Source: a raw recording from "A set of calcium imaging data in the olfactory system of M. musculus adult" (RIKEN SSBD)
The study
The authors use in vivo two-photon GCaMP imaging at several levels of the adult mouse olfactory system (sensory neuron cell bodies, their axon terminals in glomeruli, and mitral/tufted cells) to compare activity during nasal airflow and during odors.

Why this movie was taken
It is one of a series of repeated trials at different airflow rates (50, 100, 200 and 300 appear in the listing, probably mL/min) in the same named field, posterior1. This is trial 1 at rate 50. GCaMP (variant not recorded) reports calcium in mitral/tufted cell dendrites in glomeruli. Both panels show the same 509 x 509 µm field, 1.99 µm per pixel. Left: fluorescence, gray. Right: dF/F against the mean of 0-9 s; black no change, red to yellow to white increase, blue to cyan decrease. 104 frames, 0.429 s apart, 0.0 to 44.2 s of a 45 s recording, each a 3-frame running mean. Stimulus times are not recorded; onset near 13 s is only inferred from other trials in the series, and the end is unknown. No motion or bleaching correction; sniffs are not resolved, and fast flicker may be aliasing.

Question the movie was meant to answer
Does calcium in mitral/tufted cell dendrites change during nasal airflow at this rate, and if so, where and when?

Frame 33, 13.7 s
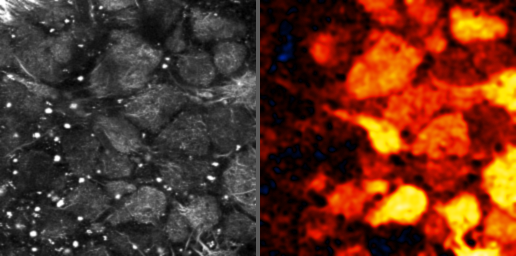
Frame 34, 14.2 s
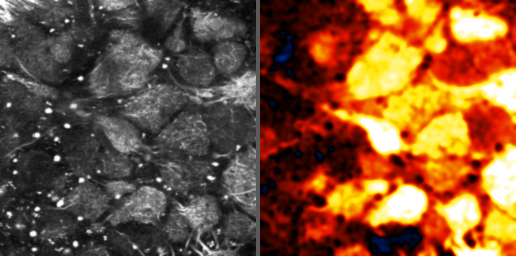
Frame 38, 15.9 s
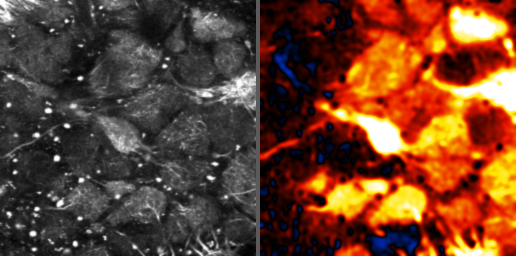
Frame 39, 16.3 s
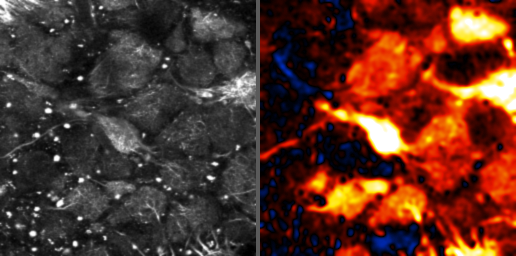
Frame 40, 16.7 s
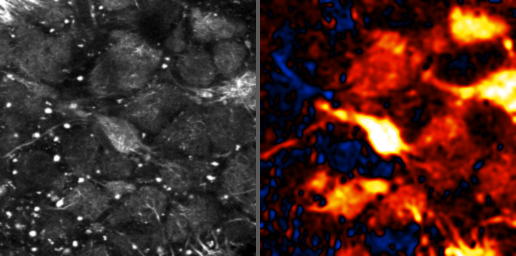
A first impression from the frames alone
Glomeruli hit at the same moment stay active for very different, reproducible times. Seen: several tufts clear within about 3 s, whereas the narrow tuft declines for over 10 s, losing its tapering process by about 24.5 s and ending as a rod along one side. The notes report a 12-13 s response in every trial at this rate and sustained responses in many of the same glomeruli at rate 200. Inference: the time course is a property of each glomerulus, set by receptor adaptation, input strength relative to saturation, or local recurrent excitation. If weak flow yields mostly transient and strong flow sustained responses, duration could signal flow rate alongside amplitude.

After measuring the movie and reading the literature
Same airflow, different response durations per glomerulus
When a weak air stream starts in one mouse's nose, twelve neighbouring smell-processing units switch on together but fade at different speeds, with nearly the same differences in all four repeats; why they differ was not tested.

A glomerulus pools the dendrites of mitral and tufted cells that listen to one receptor type. This movie asks how such pools respond when air, without a named odor, flows through the nose. The cause of what follows could not be tested: no flow record, filtered-air control, indicator calibration or sensory-axon imaging of these glomeruli was available.

The observation is real. Twelve tufts rise together within 0.2-0.3 s, a spread raster scanning can explain, then part company. In 4 of 4 trials at rate 50 the narrow central tuft is the most sustained of 12. It takes 8.4-10.1 s to fall to a fifth of its peak; upper-right, which peaks as high, takes 3.7-4.1 s. Four repeats give nearly the same value for each tuft: ICC 0.96, against at most 0.74 in 5,000 shuffles. Drift, clipping, background glow and the 3-frame averaging cannot produce a contrast this large. The 'rod' left at the end is a resting structure.

In single trials, the sustained fraction exceeds every rate-50 value in 9 of 12 tufts at 100 and 12 of 12 at 200. But the order is not fixed: the right tuft overtakes the narrow one at both rates. Nor does the onset peak ignore rate: at 200 it is above all rate-50 trials in 8 of 12 tufts.

What sets duration? Plateaus at 100 and 200 mostly halve at 23.5-24.1 s, suggesting about 10 s of flow. Between equal brightness levels (1.7 to 0.8) the narrow tuft falls in 3.1-4.5 s during weak flow but 1.4 s after strong flow ends, so part of its slow decline is continuing drive. Other measurements go against a simple adaptation account. Lower levels at rate 200 fall as slowly as, or more slowly than, at rate 50. I2's decay fails to quicken in 2 of 4 trials. A third or more of plateau lingers in the narrow tuft and I2 after offset at 200. And two fast tufts decay after onset just as they do when flow stops, as a brief opening puff would cause. Adaptation is my slight favourite at 45%; a puff plus different sensitivities is close behind, with slow clearance contributing.

The source paper could not be read; Figure 1E may plot the rate series. The nearest paper opened, PMC8059884, shows diverse adapting and sustained tuft responses to odors; PMC6768483 shows rate-dependent clean-air responses in sensory axons. What is left is a clean airflow example in one field of one animal: a new case of a known kind.

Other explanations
1. Opening puff at every rate, then weak steady flow that only sensitive glomeruli register: not excluded, about 35%. Fits the similar onset peaks, rate-graded plateaus and offset-like fall of two fast tufts. Duration would then reflect sensitivity to weak flow, not adaptation speed. Against: the order at 100 and 200 is not just the rate-50 order shifted up (right overtakes narrow).

2. Slow calcium clearance or after-discharge in the narrow, I2 and low-left tufts: a real contributor, about 20% as main cause. For: long post-offset tails. Against: narrow falls 2-3 times faster from 1.7 to 0.8 after offset than during weak flow, and clearance does not make rate-graded plateaus.

3. Indicator saturation or nonlinearity: contributor, not sole cause. With saturation assumed at 1.05 times peak, the narrow tuft's sustained fraction drops from 0.34 to 0.05, upper-right's to 0.01; late/mid ratio 0.27 against 0.08. Supralinear calcium readout could also make exponential decay seem to speed up at low signal, so the time constants in a check are weak evidence; the level-matched times in a check replace them.

4. Display saturation, or one shape scaled by amplitude: rejected at rate 50; no clear relation to peak (rho 0.31, p 0.33).

5. Trace odor in the air: not excluded; overlaps with all above.

6. Neuropil spill, drift, 3-frame averaging: do not explain the main contrast.

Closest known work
Nearest: PMC8059884 (opened by passages). Glutamate and calcium in M/T tufts with odors: glomeruli differ in duration; responses are sustained, adapting or facilitating; dynamics change with concentration; the two signals agree in the same glomerulus (r 0.87-0.90). Same: glomerulus-dependent time course, altered by stimulus strength. Differs: odor, not airflow. Left as new: the same kind of reproducible diversity over seconds during plain airflow, with rate-graded plateaus, in one field.

PMC6768483 (opened by passages): lateral-bulb sensory-axon glomeruli respond to clean-air and vacuum flow, some scaling with rate. Differs: input axons; decay over seconds not described in the passages read.

PMC3027679 (opened by passages): rat M/T units and LFP under deodorized airflow at three rates. Differs: electrophysiology, no glomerular durations.

PMC6597857 (opened by passages): mitral responses to an odor inhalation outlast tufted ones (median 1.31 against 0.79 s). Differs: single inhalations.

PMC8578712 (opened by passages): multisynaptic pathways contribute to adaptation of glutamate drive; odor only.

PMC8691435 (abstract only): honey bee glomeruli code clean-air intensity and dynamics.

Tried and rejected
- 'Rod' as the last active compartment: resting structure.
- Collapse by amplitude or saturation correction: failed to remove the contrast, though saturation correction shrank it.
- Neuropil spill as the source of the narrow tuft's tail: failed.
- Onset differences as a real sequence: consistent with raster order.
- Decay speeding up at offset as general proof of adaptation: narrowed after level-matched tests, which were mixed.
- Peak independent of rate: dropped, 8 of 12 tufts peak higher at 200.
- A fixed glomerular order at all rates: dropped, the narrow tuft is second at 100 and 200.
- Single-exponential fits: unstable in many tufts.
- Ripple on plateaus: not interpreted, may be aliased breathing.
- Not pursued: one quiet glomerulus dips during flow and rises 0.12-0.23 at 27-33 s in 6 of 6 movies.

